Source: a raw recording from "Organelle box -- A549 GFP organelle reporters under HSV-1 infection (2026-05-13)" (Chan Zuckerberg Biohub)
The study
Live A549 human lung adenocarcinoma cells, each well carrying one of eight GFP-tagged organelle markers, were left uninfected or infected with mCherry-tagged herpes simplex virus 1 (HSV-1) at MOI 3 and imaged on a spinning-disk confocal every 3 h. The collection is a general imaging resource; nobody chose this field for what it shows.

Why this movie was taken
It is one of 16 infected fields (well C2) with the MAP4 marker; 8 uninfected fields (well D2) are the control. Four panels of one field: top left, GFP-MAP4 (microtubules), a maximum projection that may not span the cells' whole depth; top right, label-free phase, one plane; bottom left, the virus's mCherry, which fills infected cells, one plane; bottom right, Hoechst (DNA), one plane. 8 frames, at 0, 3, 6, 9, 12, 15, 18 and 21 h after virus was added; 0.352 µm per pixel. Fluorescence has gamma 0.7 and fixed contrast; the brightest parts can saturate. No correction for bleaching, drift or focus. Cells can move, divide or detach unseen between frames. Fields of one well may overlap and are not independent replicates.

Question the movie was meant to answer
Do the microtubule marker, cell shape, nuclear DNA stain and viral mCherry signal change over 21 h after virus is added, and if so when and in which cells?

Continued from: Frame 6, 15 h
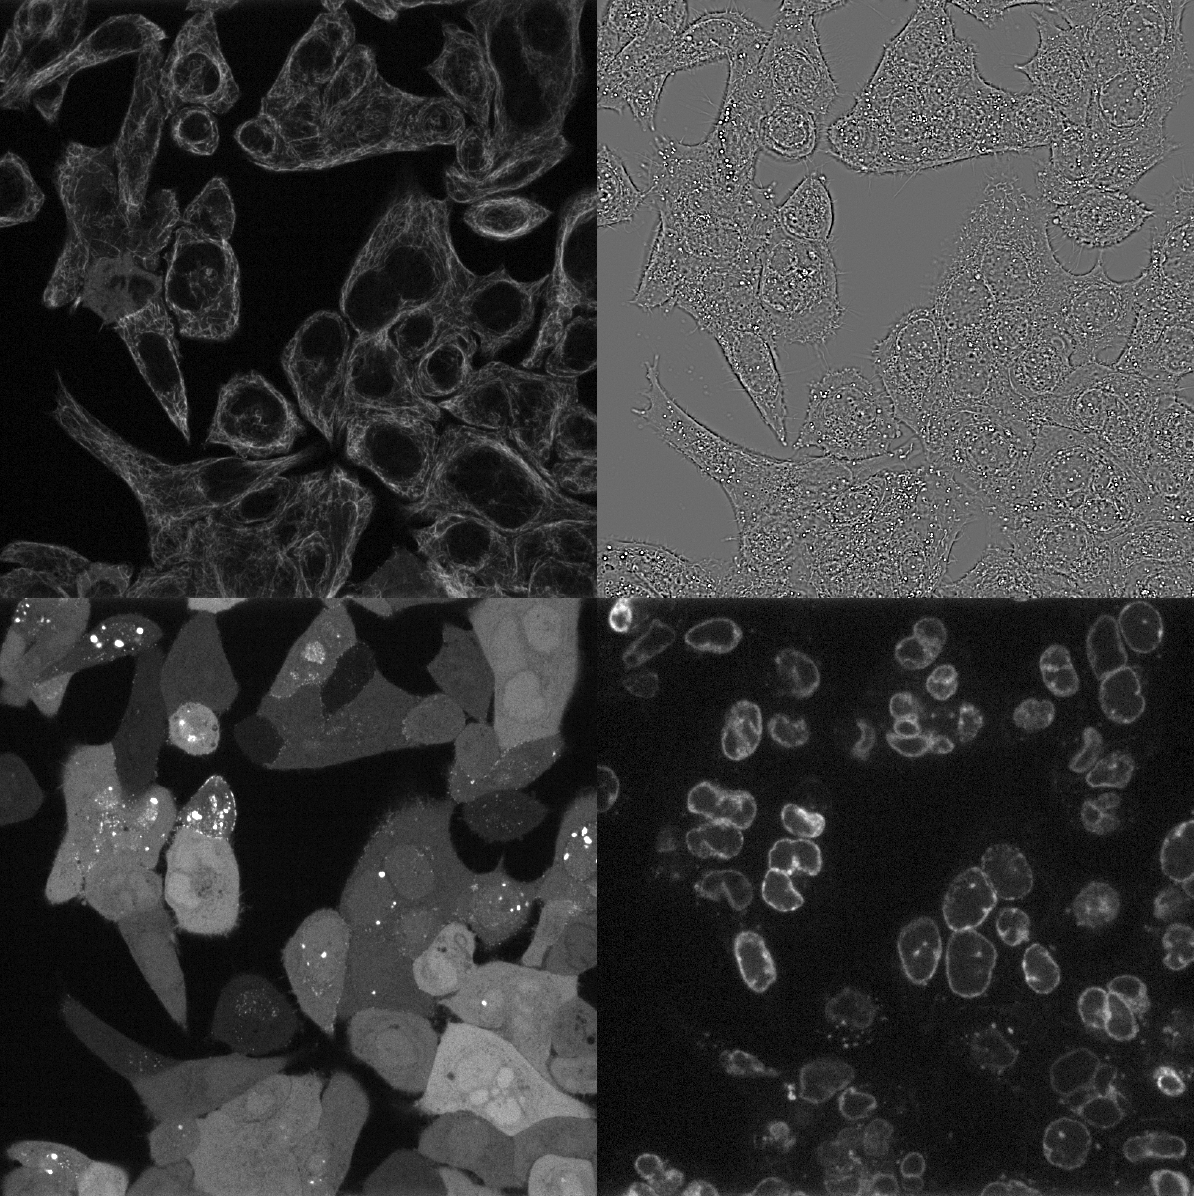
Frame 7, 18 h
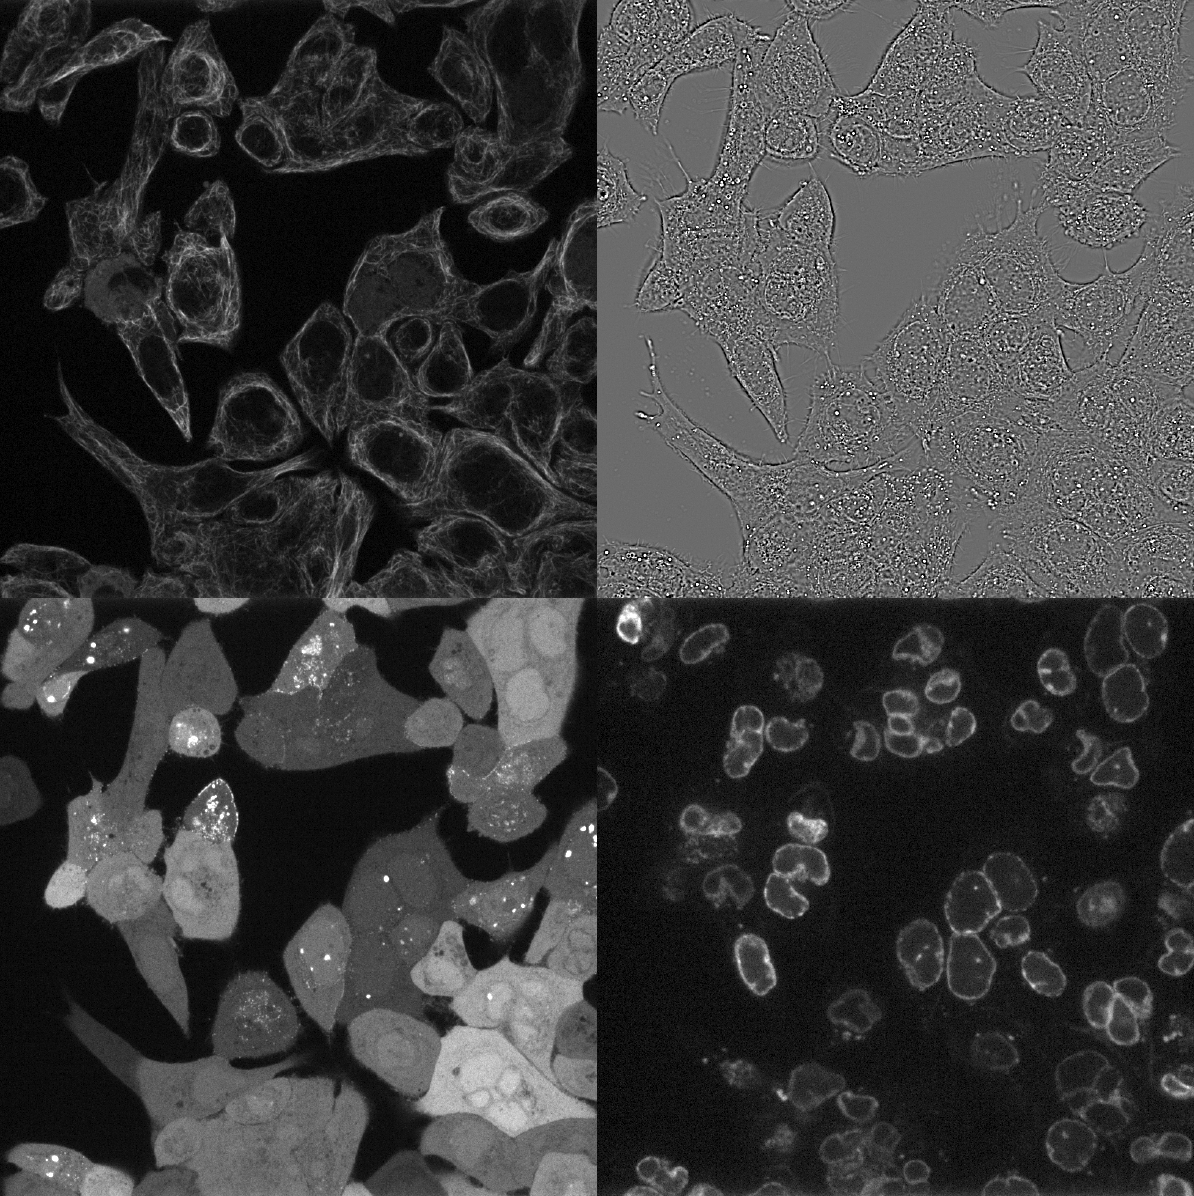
Late-starting cells are catching up in reporter. In the left island, the elongated upper cell was much dimmer than the island body at 15 h; its mCherry has almost tripled, to about two thirds of the body's level. The body did not dim, as it should if its cytoplasm had drained into the newcomer, and other late cells, including the isolated one, rose as steeply, so later expression explains this without fusion. In the upper island, two dark cells have likewise reached their large neighbour's level, but microtubule walls still enclose them.

The large central cell shows a new failure. Soluble-looking MAP4 now fills the outlines of its two upper nuclei, which were dark at 15 h, while filaments around them and chromatin rims persist. The envelope has probably become leaky enough to admit MAP4; release from lost filaments could supply it, and a haze lying above the nuclei cannot be excluded in a projection. Late nuclear-envelope damage is known in HSV-1 infection (PMC6584977).

The hazy left-island cell has rounded. Beside it the small cell that re-attached at 12 h has nearly doubled its mCherry and is now brighter than its neighbours, so it remains separate. Other cells keep filaments, and the late isolated cell has gained mCherry, with puncta inside its nuclear outline and a peripheral microtubule ring. Chromatin rims persist elsewhere.

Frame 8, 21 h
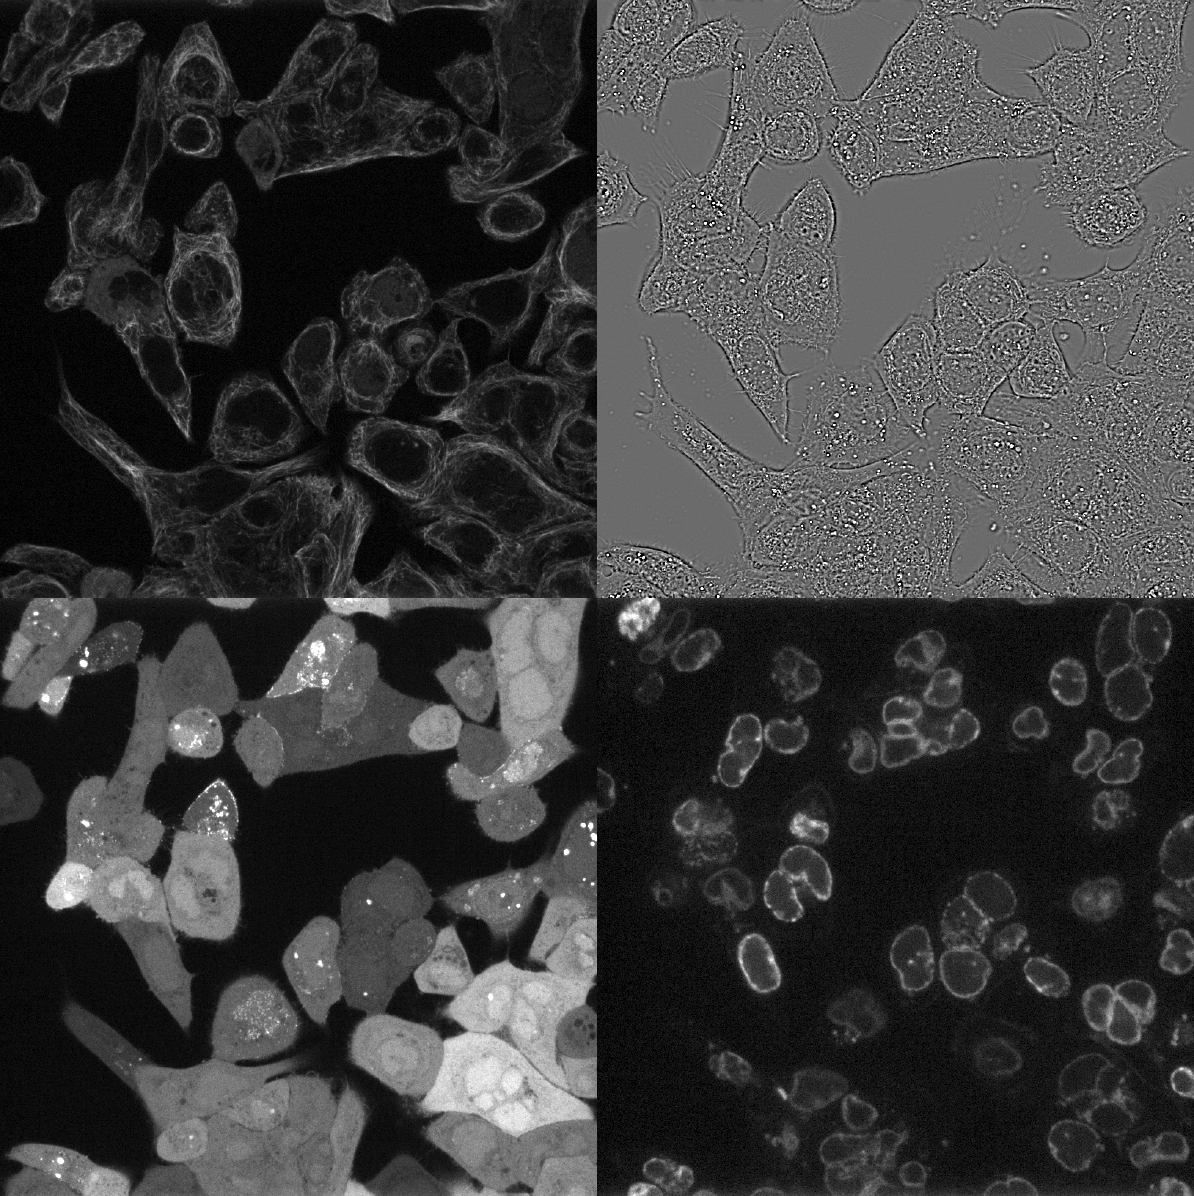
The large central cell is pulling in its edges: its broad sheet and long upper extension have contracted by about a third in area into a compact, lobed mass, leaving small remnants on the substrate. Filaments still ring its lobes, while MAP4 stays hazy over the upper nucleus and has risen over the lower one. The nucleus between them has changed from a smooth chromatin rim to a speckled, irregular outline, now crossed by MAP4 filaments, so nuclear damage and contraction are advancing together. Envelope rupture would fit, though a shifted focal plane could contribute. Weakened adhesion or stronger cortical contraction could pull the cell in.

The upper island's left and upper cells now exceed their large neighbour in mCherry, with sharp borders, so they remain separate cells. The left one has also changed state: the bright microtubule ring it had at 18 h has dissolved into diffuse MAP4 through the cell, a second example of fast, single-cell filament loss.

In the hazy left-island cell, mCherry is now concentrated in the lobed nucleus. The late isolated cell has brightened, and dense puncta fill its nuclear area. Most cells still keep chromatin rims and MAP4 filaments, so by 21 h reporter and DNA changes are widespread, while rounding and filament loss remain cell-specific.

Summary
HSV-1 turns the nucleus into a site for copying viral DNA while most of the host cell's microtubules persist. At 0–3 h the A549 cells spread and finished divisions with no detectable mCherry. By 6 h a few cells expressed the reporter, the oval cell beside the gap had chromatin pushed into a rim, and cells across the field had drawn in. Expression reached many cells by 9 h and nearly all by 12 h, at very different levels. By then, rims around dim interiors were common, consistent with growing replication compartments, though no viral DNA or protein marks these directly. mCherry puncta appeared first inside nuclei, later also in cytoplasm and at cell edges. MAP4 coarsened, formed peripheral bands or curved around widened nuclear areas; it turned hazy in only a few cells, milder than the microtubule dismantling reported in Vero cells (PMC2882321). Fusion is plausible for two left-island cells between 6 and 9 h, but later catching-up of dim cells needs only later expression. From 18 h MAP4 filled the central cell's nuclei, and by 21 h that cell had contracted. Most cells were still attached.

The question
Largely answered, with uninfected fields for comparison. Viral mCherry rises from none at 3 h to a few cells at 6 h and nearly all at 12 h, continuing in many to 21 h; three control fields stayed at background. Rimmed nuclei rose from none at 0–3 h to about 12% of measurable nuclei at 6 h, 29% at 9 h and 64% at 12 h, against 10% or fewer in controls throughout. Cell shape diverged too: MAP4-covered area fell from 85% at 3 h to 63% at 21 h, and fell in two other infected fields, while controls closed their gaps to about 95%. Ordinary motility therefore does not explain the retraction, even though it began in cells without clear mCherry. Mean MAP4 signal in covered areas fell about 38%, against 14% or less in controls, so bleaching is a small part. Hoechst fell by nearly half in controls as well, so its fading is mostly not viral; its redistribution is. No clear mitotic figure is seen from 9 h, while control cells still divided. All controls come from one other well, so a well effect is not excluded, and few nuclei were measurable.

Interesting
1. Chromatin displacement and reporter level are poorly matched: at 9 h central cells had rims with weak mCherry, while a brighter left-island sheet held one rimmed and one filled nucleus. Fusion may have shared reporter before the second nucleus was remodelled, so cytoplasmic mCherry need not report each nucleus's own infection. Moderately sure; test with a membrane marker, frames every few minutes, and ICP8 or EdU labelling with and without a viral polymerase inhibitor.

2. In the large central cell, MAP4 signal over the two upper nuclei roughly tripled between 15 and 18 h, before the cell contracted and one nucleus lost its smooth rim. Nuclear envelope failure may therefore precede detachment. Its mean mCherry stayed nearly level from 12 to 21 h, so contraction did not visibly concentrate it, perhaps because the cell thickened or leaked. Moderate to low confidence from one cell and a projection; test with z-stacks, a lamin marker and a membrane-impermeant dye.

3. mCherry puncta differ sharply between cells, but the earliest, in the small cell beside the oval cell, lay in chromatin-free holes of the nucleus, and those of the isolated and upper-island cells also began over nuclei. That favours viral assemblies over lysosomes as their origin; tagged capsid protein can also aggregate in nuclei (PMC3432071), but the tagged protein here is unknown. Test with capsid, glycoprotein and LAMP1 staining.

